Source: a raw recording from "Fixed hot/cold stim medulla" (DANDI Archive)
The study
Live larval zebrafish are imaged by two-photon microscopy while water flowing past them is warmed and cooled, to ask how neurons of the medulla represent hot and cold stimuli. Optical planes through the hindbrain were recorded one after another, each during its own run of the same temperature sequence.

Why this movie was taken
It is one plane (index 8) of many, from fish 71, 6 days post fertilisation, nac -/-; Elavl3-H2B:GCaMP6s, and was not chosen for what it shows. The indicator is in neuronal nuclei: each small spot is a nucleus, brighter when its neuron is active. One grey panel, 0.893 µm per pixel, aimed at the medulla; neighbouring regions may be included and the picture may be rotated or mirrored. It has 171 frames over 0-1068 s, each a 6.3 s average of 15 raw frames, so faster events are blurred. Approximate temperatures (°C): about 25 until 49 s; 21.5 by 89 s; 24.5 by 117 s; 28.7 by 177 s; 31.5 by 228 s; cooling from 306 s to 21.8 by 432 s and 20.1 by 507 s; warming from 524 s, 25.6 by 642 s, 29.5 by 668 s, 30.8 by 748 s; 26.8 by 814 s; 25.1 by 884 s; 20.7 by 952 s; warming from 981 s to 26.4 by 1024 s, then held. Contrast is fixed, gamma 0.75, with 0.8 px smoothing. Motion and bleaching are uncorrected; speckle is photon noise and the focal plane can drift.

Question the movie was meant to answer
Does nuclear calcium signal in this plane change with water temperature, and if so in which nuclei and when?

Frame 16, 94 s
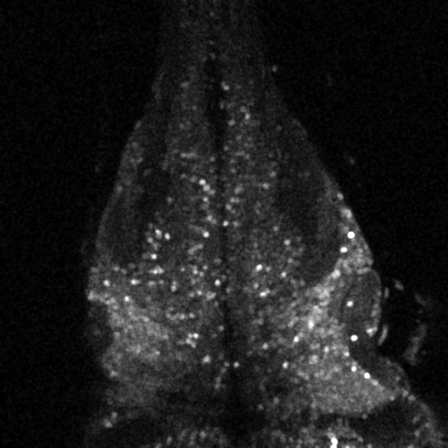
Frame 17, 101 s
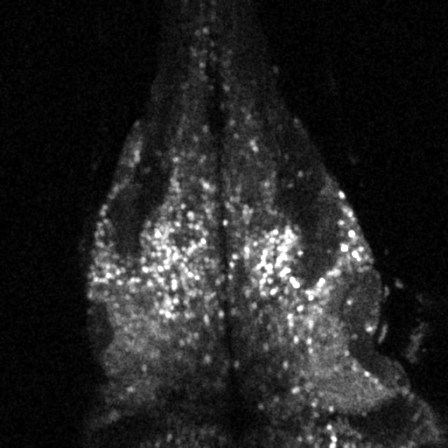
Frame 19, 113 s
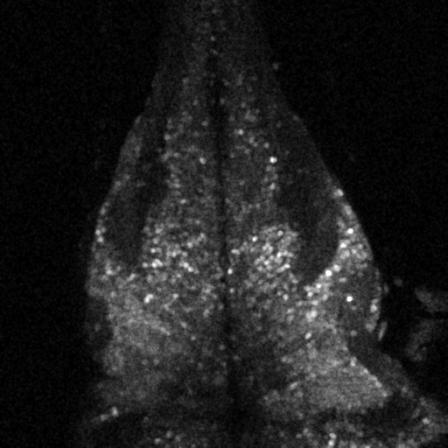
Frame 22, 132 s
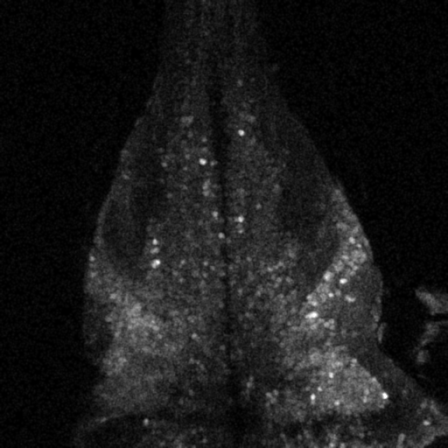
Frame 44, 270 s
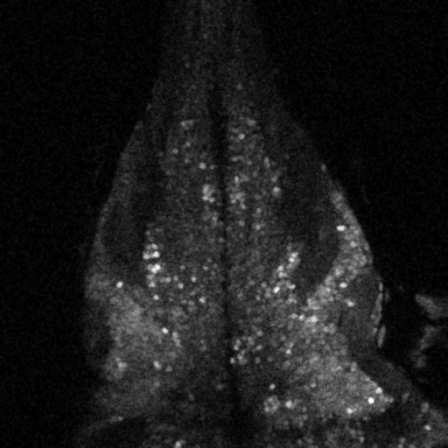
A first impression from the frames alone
Outer-edge nuclei at fixed places brighten in each cold period. Seen: at least two nuclei here stand out in matching places at 88-94 s, 427-515 s and 924-974 s, with a chain along the outer margin. In the same general depth they are faint at 57, 333-364 and 823-854 s. The notes read the 924 s appearance as a depth shift, but the return in three separate cold periods makes a cold link worth testing. They are weak in the 101 s and 911 s bursts and clear at 924 s, so they do not simply follow the bilateral ensemble. Inference: they could be peripheral ganglion or marginal hindbrain neurons excited by cold. They could also be non-neuronal nuclei or indicator whose brightness depends on temperature.

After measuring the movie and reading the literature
Some nuclei at the brain's edge brighten in cold
In one young zebrafish, 9 of 26 bright spots on one side edge of the hindbrain became brighter each of the three times the water cooled, even when only frames at one focal depth were compared, but whether cold itself, time or movement drives them is settled for few of them.

First, the limits. Of 26 bright spots in and beside the lateral lobe, 9 brighten in all three coolings and pass a depth-and-time control; only 3 keep a strong link to temperature once time since the focal switch is also removed. No structural label, cooling-free control or behaviour was available, and rewarming is never seen in focus.

The first reader's sighting is nonetheless real. The recording flips between two focal depths near the start of cooling and of warming, which alone would make lateral nuclei appear in the cold. But the cold depth is entered at about 30 °C, twice, and held until near 20 °C. Within it, a nucleus in the notch beneath the lobe goes from 120 to 242, 65 to 221 and 86 to 243; one on the lower rim and three along the adjoining edge also rise each time. The granular tissue beside them rises 1-3%, the lobe's neuropil 4-9%, and objects outside the brain change by about 12% or less. Partial correlations with temperature, given depth and time, are -0.85 to -0.91 for these, beyond every shifted control. Indicator brightness alone cannot explain up to a threefold rise beside near-flat tissue, nor nuclei that dim in the same frames.

The cells differ. Edge-chain nuclei half-rise near 24-26 °C, notch and lower rim near 21.5-23.5 °C, and these stay bright; a mid-rim nucleus fades while water remains cold. For notch and two edge nuclei temperature is the better predictor; for rim and inner nuclei, temperature and elapsed time cannot be separated.

They are not special to the edge: 44 of 256 central-field spots are cold-positive in all three coolings, against at most one with shifted temperature, and only 3 of these lie within 12.5 µm of the surface. Other planes of the same fish have cold-bright edge spots (2 of 13 and 6 of 21) or side clusters found by eye; a second fish has 4 of 98, a third none.

My reading is cold-excited neurons within a wider hindbrain population. A peripheral ganglion is a guess; the lobe looks more like neuropil. Movement may contribute: mid- and lower-rim nuclei jump just after the burst at 911 s, while the notch dips in displaced or smeared burst frames, so independence from the bursts is only half right.

No source paper was found. The nearest opened work, PMC8996001, reports a widespread hindbrain calcium surge on cooling to 11 °C; what remains new is only selectivity at mild cold in a few lateral nuclei of one fish.

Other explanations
1) Focal shift as main cause of the core rise (about 8%). For: a large two-state shift makes them vanish at other times; depth index drifts to 0.16-0.20 at 94-107 s. Against: within state A the index barely differs between warm and cold parts, and partial correlations survive it. 2) Indicator brightness depending on temperature (about 3%). Against: granular mass up 1-3%, neuropil 4-9%, while these rise up to about threefold; other nuclei dim in cold. 3) Time since cooling flow began, or flow itself, rather than temperature (about 15%, more for rim cells). For: 6 of the 9 passing spots lose r below -0.5 once this is removed. Against: 3 keep it; time adds little once temperature is known. 4) Movement or arousal (about 25%, overlaps the main reading). For: mid- and lower rim jump just after the 911 s burst, and ensemble activity of 12-27% above baseline also occurs at 395-439 s, when several nuclei half-rise. Against: edge chain passes half-rise at 873-904 s, before that burst. No behaviour was recorded here. 5) Peripheral ganglion neurons (about 15%). For: flank position; bilateral clusters in planes 13 and 15. Against: no marker or stack; lobe looks like sparse neuropil (inference). 6) Non-neuronal nuclei (about 10%). Against: elavl3 line; outside elongated objects stay flat.

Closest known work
PMC8996001 (opened) is nearest: nuclear GCaMP6s, 5-7 day zebrafish, calcium imaging of hindbrain and pretectum during gradual cooling to 11 °C. Same: hindbrain nuclear calcium rises with cooling. Differs: a widespread surge, attributed to failing ion pumps at far lower temperature, not a minority of nuclei at 20-26 °C beside near-flat neighbours. PMC7607007 (opened): skin sensory neurons at the lateral edge of rhombomeres 7/8; no temperature test and no established positional match. PMC13742151 (not opened, abstract): cold-responsive neurons in mouse lateral parabrachial nucleus. Left as new: only the selective, repeated, mild-cold response of a few lateral-edge nuclei in this fish. Larval zebrafish temperature maps recalled from memory were not retrieved and are leads only.

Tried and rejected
Raw cold-versus-warm images of other movies mix two focal states; in fish 76 they gave a global cold increase that reversed once depth was matched, so they were discarded. Upper rim and outermost edge spot were dropped, and 16 of 26 spots fail the three-cooling test. A margin nucleus farther caudal, crop (49,45), does not follow cold: high in mid-cooling, low in deep cold, so 'the outer edge' as a whole is not cold-tuned. The left flank of this plane shows mostly modest increases, e.g. (295,94) 114/82, and one spot flat, 52/51. Averaging and display: 6.3 s averages, smoothing and fixed contrast cannot create a change lasting minutes in some nuclei and not their neighbours, but they clip the brightest, blur bursts, and with uncorrected motion probably contribute to the dips at 101 and 911 s. A single plane cannot tell axial motion of one cell from activity with certainty.

